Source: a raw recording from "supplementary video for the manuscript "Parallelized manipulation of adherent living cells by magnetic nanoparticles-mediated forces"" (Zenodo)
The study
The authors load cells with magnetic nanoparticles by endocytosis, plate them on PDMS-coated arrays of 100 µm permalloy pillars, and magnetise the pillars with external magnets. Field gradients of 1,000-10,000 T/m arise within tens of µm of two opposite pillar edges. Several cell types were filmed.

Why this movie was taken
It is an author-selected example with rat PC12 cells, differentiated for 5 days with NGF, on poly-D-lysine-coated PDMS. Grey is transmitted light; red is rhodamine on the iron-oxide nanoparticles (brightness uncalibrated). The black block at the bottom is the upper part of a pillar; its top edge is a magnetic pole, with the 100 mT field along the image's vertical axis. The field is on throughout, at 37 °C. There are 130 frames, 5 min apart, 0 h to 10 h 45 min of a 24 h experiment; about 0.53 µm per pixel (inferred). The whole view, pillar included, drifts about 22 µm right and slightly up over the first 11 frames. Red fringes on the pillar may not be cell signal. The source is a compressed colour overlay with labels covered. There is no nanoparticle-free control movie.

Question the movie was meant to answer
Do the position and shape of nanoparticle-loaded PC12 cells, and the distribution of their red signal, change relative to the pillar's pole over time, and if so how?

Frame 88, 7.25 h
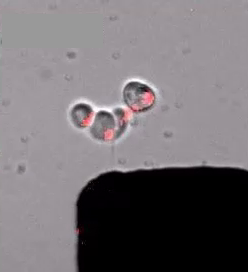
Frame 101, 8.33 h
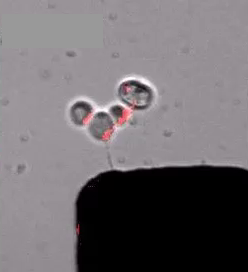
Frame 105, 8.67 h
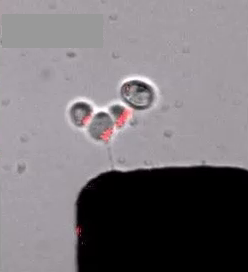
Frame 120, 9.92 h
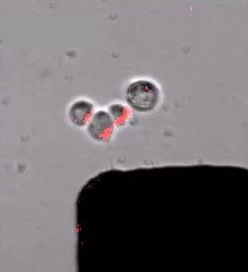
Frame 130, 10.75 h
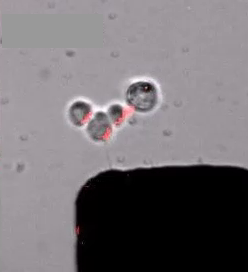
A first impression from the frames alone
Three separate cells hold cargo on the same diagonal flank, while the fourth does not. Frames: after the lobed group separates, the round, oval and slender bodies all keep cargo on the flank that faces both the pole and the former spread cell, for over 2 h. The former spread cell has cargo on the side away from the pole. Inference: a shared direction in three cells suggests a common vector, which makes it the best remaining sign of magnetic bias here. However, near a pillar corner the pull should change direction from cell to cell, and the same flanks of the round and slender bodies also face neighbours. Parallel, pole-converging and contact-directed biases are therefore three distinguishable explanations.

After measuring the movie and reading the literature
Three cells share cargo side; cause unproven
In three of three neighbouring nerve-like cells, swallowed magnetic particles stay for nearly three hours on the lower-right flank, roughly toward the magnet, but the direction changed earlier in the movie and only one of five usable cells in another movie fits magnetic pulling.

The cause cannot be tested here: there is no field-off, rotated-field or particle-free movie. What is seen is limited but real. In frames 97-130, 3 of 3 non-spread PC12 bodies keep nanoparticle cargo on the lower-right flank in every frame: round -39, oval -51, slender -44 degrees (0 right, -90 down), at three thresholds.

Several measurements narrow this. Over a third of the slender body's red lies in a bridge outside its outline; with it the vector is -17 degrees. The round cell's cargo pointed almost straight down in the first hour, then near -60, and reached about -40 only late. The fourth cell is opposite the pole for only seven frames and then mostly undetectable; hours earlier its cargo did face the pole.

A pillar model with assumed thickness and magnetisation fits the round and oval cells late in the movie and the slender cell poorly. The oval cell is the best single case, because no neighbour lies on its cargo side and a thin tube runs from there to the pillar. In S11 left, 5 of 5 outlined cells lean right or down-right and 4 of 5 are within 30 degrees of the model, but three of them also lean toward their cluster; only two lean away, one with very little signal. In S10 only 1 of 5 usable bodies fits; an isolated round cell in a similar modelled gradient has central cargo. Across eight S11 cells, one common direction fits nearly as well as the model (19 against 17 degrees RMS), and shuffled model angles do as well 7% of the time. Converging pull is therefore not separated from a parallel bias.

The data are a thresholded, compressed, two-dimensional colour overlay of author-chosen fields, and frames 97-130 were chosen after viewing. Red is offset by 1-3 pixels, rightward in S10 but left and down at one spot here. Such shifts move the angles by 10 degrees or more, and 4,2 pixels would remove the slender cell's direction, but not the round or oval bias. Cargo height is unknown, so rolling can look like displacement. Two of the three bodies came from one lobed group, so they are not independent.

Magnetic pull is the likeliest contributor, at about even odds. An earlier study reported particles gathering in the part of the cell facing a magnet, less in moving cells, and the source paper states the general mechanism. What remains new is only the per-cell direction near a pillar corner, and its cause is unproven.

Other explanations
Ordinary polarity or inherited position: about 25%. For: oval and slender came from one lobed body with cargo along its lower-right edge, so there are effectively two independent objects; directions drift over hours; 4 of 5 S10 bodies do not fit the pull. Against: 5 of 5 S11-left cells lean the same general way.

Contact-directed cargo or cargo at cell junctions: about 15%. For: round's flank also faces oval (-34 deg), so round cannot separate the two; slender's red forms a bridge; in S11 left C, D and E lie within 46 deg of the direction to the cluster centre. Against: oval, and S11-left A and B (150-161 deg from the cluster centre). A is weak: 16/27 frames, median 8 px. The 77 deg nearest-neighbour residual is a poor test of contact, because centroid direction is not contact position.

Parallel bias from misregistration or optics as sole cause: about 10%. For: a rightward offset in S10 and a single direction fitting nearly as well; 4,2 px would remove the slender bias. Against: about 6,6 px would be needed for round and oval, and red sat on several sides of the fourth cell.

Threshold and bleaching: red area falls from 1855 to 700 px in 12 frames. This can shrink a broad patch and move its centroid, and may account for part of the early change in the round cell, but would not choose a side alone.

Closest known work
Nearest: PMC5006615 (opened). Fe7C3@C particles in HT1080 cells near a permanent magnet gradually accumulate in the part of the cell facing the magnet (Fig. 3), less so in cells that change position or shape. Same: magnet-facing cargo that depends on cell motion. Differs: cell type, particles largely outside endosomes, millimetre magnet. Left as new here: only the per-cell cargo directions near a micropillar corner in PC12 cells, without proof of cause.

PMC7555211 (opened): the source; same mechanism stated in general, no vectors.

PMC12227070 (opened, passages): endosomes moved toward a magnetic tip, t1/2 about 352 s. Differs: injected particles, movable tip.

PMC5962660 (opened, passages): review of nanomagnetic forces, including tau repositioning in neurons.

PMC6364403 (opened, passages): no relevant passage found.

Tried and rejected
Tests that the claim needs: field off, rotated field, no particles (none can be run; no such movie). Local gradient versus common direction: run, not decisive. Registration: run; offsets of 1-3 px, inconsistent in direction between movies, change the angles but do not remove round and oval. Contact: oval argues against it, round cannot tell, S11-left C, D and E are ambiguous. Constancy over the movie: rejected for the round cell. 'The fourth cell never had the bias': rejected. S10 outlines R1, O1 and M were wrong; R1 was redone, O1 and M dropped, O2 has signal in only 2/85 frames. One crescent registration estimate was contaminated by a neighbour and replaced. My earlier draft treated the S11-left repeat as cleaner, and the registration and contact tests as more decisive, than they are.

